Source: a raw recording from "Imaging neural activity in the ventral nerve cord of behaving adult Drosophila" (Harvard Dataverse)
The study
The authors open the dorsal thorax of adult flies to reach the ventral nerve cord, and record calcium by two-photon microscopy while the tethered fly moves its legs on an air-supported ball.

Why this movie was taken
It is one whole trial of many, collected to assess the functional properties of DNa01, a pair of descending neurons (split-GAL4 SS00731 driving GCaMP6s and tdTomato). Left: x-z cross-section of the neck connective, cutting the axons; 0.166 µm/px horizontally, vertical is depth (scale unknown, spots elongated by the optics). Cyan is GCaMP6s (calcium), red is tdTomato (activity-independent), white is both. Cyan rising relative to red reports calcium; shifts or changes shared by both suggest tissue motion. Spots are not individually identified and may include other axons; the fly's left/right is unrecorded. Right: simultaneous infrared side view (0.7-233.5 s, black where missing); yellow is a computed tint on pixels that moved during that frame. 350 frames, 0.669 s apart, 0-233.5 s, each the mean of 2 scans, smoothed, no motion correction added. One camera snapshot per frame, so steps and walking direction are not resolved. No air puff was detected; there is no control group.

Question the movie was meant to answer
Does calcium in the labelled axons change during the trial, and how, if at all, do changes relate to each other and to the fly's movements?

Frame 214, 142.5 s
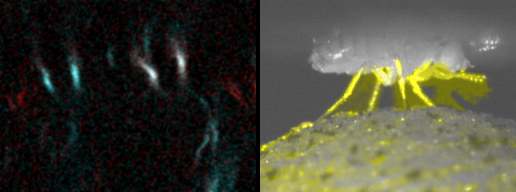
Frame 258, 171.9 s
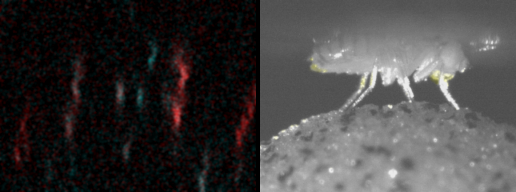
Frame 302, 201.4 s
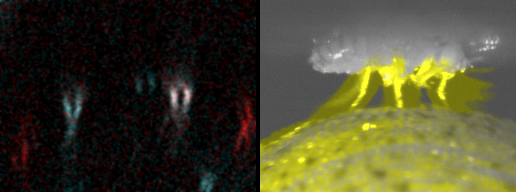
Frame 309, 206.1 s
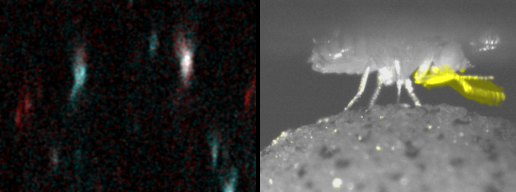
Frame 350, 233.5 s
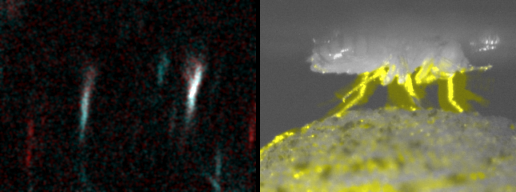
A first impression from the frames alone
Calcium in both axons stays at its standing floor while the fly grooms, and rises only when ball movement returns. From about 206.7 to 228 s the ball is nearly still, but the forelegs and later the hindlegs (226.8 s) move strongly. Both axons fall to a tdTomato lead (213.4, 220.1, 226.8 s) and stay there, as low as in quiet standing at 86.3 and 173.3 s. They recover only as walking-like movement returns (233.5 s). Drive to these axons is therefore probably gated by locomotor state, not by leg movement in general. Front and rear grooming give the same floor. This is one grooming episode in one trial, and the grooming is inferred from single snapshots.

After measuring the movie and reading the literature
Walking-linked neck neurons stay quiet while fly grooms
In this fly, calcium in two neck axons that is high during walking ran down over about 8 seconds once walking stopped, stayed as low as in standing while the fly groomed with its front and then its hind legs, and rose again only when walking-like movement resumed.

First the limits. The claim that matters, calcium at its standing floor during grooming that outlasts the post-walking decay, rests on one episode in one fly. It could not be tested in the three other movies, and nothing here separates a locomotor state from coordinated all-leg movement, or an active gate from simple lack of drive.

DNa01 cells send brain signals to the leg centres, so it matters whether they are active whenever legs move or only when the fly walks. The end of this trial is a natural test. The fly stops at about 205 s, grooms with its forelegs for roughly 15 s, stands briefly, rubs its hind legs and then steps again.

In walking, the calcium ratios of the two probable DNa01 axons average 2.15 and 0.86. At the floor they are 0.39 and 0.18 in foreleg grooming, 0.43 and 0.17 in the stand that follows, 0.49 and 0.23 in hindleg grooming, and 1.22 and 0.92 when stepping returns. tdTomato is steady and a neighbouring green axon stays visible. Averaging two scans and smoothing affect both channels, so they cannot make green alone fall, though display processing makes fold changes approximate.

The first reader's timing needs correcting: the axons decay with a half-time near 2 s, at the rate of a mostly quiet stop, and arrive at about 214 s. The early bout is therefore uninformative. The informative part is 14 foreleg and 7 hindleg grooming frames at the floor. Walking frames with matched leg movement are four to five times higher.

More broadly, both axons fall in 32 of 32 stops across four movies, and no stop contains a clear rise. Resumptions are followed by a rise in 30 of 30 cases for the left axon and 29 of 30 for the right. A second hindleg bout in the same fly falls throughout. Against this, foreleg and hindleg movement correlate with calcium almost as well as ball movement, and regression could not separate them.

The best reading is walking-related drive with none detectable in grooming. It is not surprising: the source links DNa01 to locomotion and turning, later work compared walking with not walking and saw DNa01 hyperpolarize at a stop, and population imaging finds largely separate walking and head-grooming axons. I did not find grooming separated from standing for identified DNa01, so this is a small new case of a known kind. The paper's figures and movies were unavailable and may already show it.

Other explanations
1. Time since walking stopped alone. Explains the first ~8 s of this bout and every short bout in other movies. It leaves calcium at the floor through 7 more seconds of foregrooming and 7 frames of hindleg grooming only if grooming adds no drive, which is the claim. About 5% as a complete alternative.
2. Signal follows number of moving legs, load or stepping feedback. Grooming moves one leg pair while four legs stand, so all-leg movement is confounded with walking. Not excluded; about 20% as a contributor. Brain recordings of the sister cell DNa02 rise ~250 ms before movement, which argues against pure feedback but is another cell.
3. Motion, focus, bleaching, saturation, projection or averaging. The movie is a mean of 2 scans, smoothed, gamma-encoded and contrast-clipped. Averaging doubles or splits spots when tissue moves, and smoothing blurs, but both act on the two channels alike and cannot make green alone fall for 16 s. Clipping could compress walking values and noise could set the floor, so absolute fold changes are approximate; a small drive below the display floor could be hidden. Stills excerpting is excluded by reading all frames. Under 2% as the cause of the main effect.
4. Grooming pushes the axons below standing. The stand right after is equal (0.43, 0.17 against 0.39, 0.18). No support.
5. Front and rear grooming differ. Hindleg values are +0.10 (L) and +0.05 (R) above foregrooming, begin with a posture shift and small ball movement, and lie within other standing values. One bout of each at the floor; cannot tell.

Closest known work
Nearest: PMC6197219 (opened): same neurons and dataset; locomotion- and turn-linked activity. Left as new: only the explicit statement, for one fly, that the signal stays at its standing level through prolonged fore- and hindleg grooming.
PMC12778575 (opened, passages): DNa01 jGCaMP7s/CyRFP1, 10 flies, left+right sum compared walking vs not walking, higher in walking for many DN types; not-walking set by a ball-speed threshold, so grooming is not separated from standing in passages read.
PMC12279373 (opened, passages): DNa01 and DNa02 hyperpolarize in an example when the fly stops; DNa02 firing drops in immobility; grooming mentioned only as excluded footage.
PMC9605690 (opened, passages): nearly 100 descending axons per fly; walk-encoding and head-groom-encoding DNs largely separate; joint angles add little beyond behaviour class. Same principle; axons not identified as DNa01.
PMC6395010 (opened, passages): brain activity rises globally in walking but not grooming. Same contrast, not cell-specific.
PMC11186778 (opened, passages): DNa01 in a walking/steering connectome cluster, grooming DNs in another; stimulating DNa01 drives turning. No DNa01 recording in grooming in passages read.
PMC11215313 (opened, passages): review listing grooming and steering DNs separately.

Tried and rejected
Focus or motion loss (stable tdTomato, middle-axon control), saturation, bleaching, mask choice (two masks agree). Suppression below standing and a front/rear difference (not supported). Grooming bouts in other movies as tests of the floor (all overlap the decay; they support only 'falls during grooming'). In fly3 frames 161-167 the hindleg score was tripped by the abdomen tip; excluded. In fly1_1443 my first pass missed most of a hindleg bout because slight ball jitter broke the stop criterion; now included. Linear regression on ball, foreleg and hindleg tint: too collinear to separate.

